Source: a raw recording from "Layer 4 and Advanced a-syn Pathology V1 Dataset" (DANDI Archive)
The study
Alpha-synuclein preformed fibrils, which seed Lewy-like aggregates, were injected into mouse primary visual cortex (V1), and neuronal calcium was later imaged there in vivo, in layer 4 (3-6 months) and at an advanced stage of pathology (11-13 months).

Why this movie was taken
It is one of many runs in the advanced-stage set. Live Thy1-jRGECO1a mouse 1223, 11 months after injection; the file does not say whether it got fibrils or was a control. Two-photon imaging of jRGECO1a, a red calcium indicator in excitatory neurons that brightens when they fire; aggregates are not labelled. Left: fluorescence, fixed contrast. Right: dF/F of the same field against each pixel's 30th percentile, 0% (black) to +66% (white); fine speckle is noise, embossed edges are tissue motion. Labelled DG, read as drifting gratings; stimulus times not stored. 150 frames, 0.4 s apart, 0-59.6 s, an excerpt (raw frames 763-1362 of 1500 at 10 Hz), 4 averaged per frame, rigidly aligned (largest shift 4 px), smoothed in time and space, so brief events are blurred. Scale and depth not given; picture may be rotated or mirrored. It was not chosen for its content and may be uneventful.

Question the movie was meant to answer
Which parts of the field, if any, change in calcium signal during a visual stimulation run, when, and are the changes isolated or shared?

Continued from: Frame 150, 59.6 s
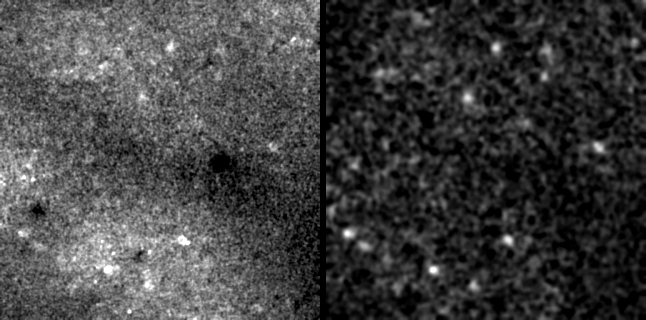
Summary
Excitatory neurons in this V1 patch carry jRGECO1a, which brightens as spikes let calcium in and dims as calcium is cleared. Two patterns overlap. Single cells fire in turn, mostly for a second or two, and the neuropil rises across the field about a dozen times: most clearly near 5.2, 8.8, 10.8, 27-30, 38.8, 48.4 and 56.0 s, more modestly near 13.2, 16.4, 35.2, 44.0 and 52.4 s. At 38.8 s five widely spaced neurons fire strongly together within such a rise, and four of them fire together again at 59.6 s. Near-silent periods follow, notably around 18.0, 45.6, 49.6 and 57.6 s.

Tissue displacement is clearest at about 6-11 s and 27-30 s, when fixed bright puncta lose contrast or leave their usual pattern, so some cells may have been exchanged then. During the quiet periods those puncta keep their brightness while the diffuse signal falls, by almost a fifth at 18.0 s, so the silences are probably real. Firing also returns in place: a lower-cluster neuron and a cell above the dim band are active at both 43.6 and 59.6 s.

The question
The movie answers this partly. Calcium signal changes across the field, in scattered round cells, in the lower cluster and in diffuse neuropil. Isolated changes are clearest at 15.6-16.0 s (a cell near the small left vessel) and 41.2 s (a cell at the lower cluster's edge, with low surrounding neuropil). Shared changes are clearest at 38.8, 47.2-47.6 and 59.6 s, when distant cells light up together, and in the neuropil rises, of which those at 8.8, 10.8 and 27-30 s are least certain because the tissue moved. Gratings probably cause part of this: a component with a period of about 4 s stands out in four other grating runs, including two from this mouse, and not in a spontaneous run of another mouse. Here it is weaker, clearest from 44 to 56 s, and extra rises fall between, so running or arousal may add to it; stimulus and running times are needed to prove either. Nor can the activity be linked to alpha-synuclein, since treatment is unknown and aggregates are unlabelled.

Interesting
1. Several active neurons contain or overlie bright puncta that persist after their firing ends (16.0, 44.4, 48.4 s). jRGECO1a is known to collect in lysosomes as a non-responsive pool (PMC4846379), and age-related lipofuscin is another candidate. I am fairly sure of the association, unsure of the contents. Spectral imaging, then lysosomal and phospho-synuclein staining of the same cells, would test it.

2. The same widely spaced neurons fire together at 38.8 and 59.6 s, two of them also at 47.2 s, and another pair repeats at 10.8 and 13.2 s. They may share grating preference or belong to a cortical ensemble, as described in mouse visual cortex (PMC8376248). Confidence is fairly high for the repeat, low for the cause. Stimulus-aligned tuning curves over many trials and single-cell optogenetic stimulation would test it.

3. Neuropil and somata can separate in time: the brightest somata quieten by 44.4 s while neuropil holds, and somata lead neuropil at 47.2-48.4 s. Neuropil in V1 carries a widespread signal that nearby somata follow only partly (PMC5519560), so input and local output may be partly uncoupled. Confidence is moderate for the timing, low for the mechanism, with few events. Volumetric imaging with a calcium-insensitive marker and running and pupil records would test it.

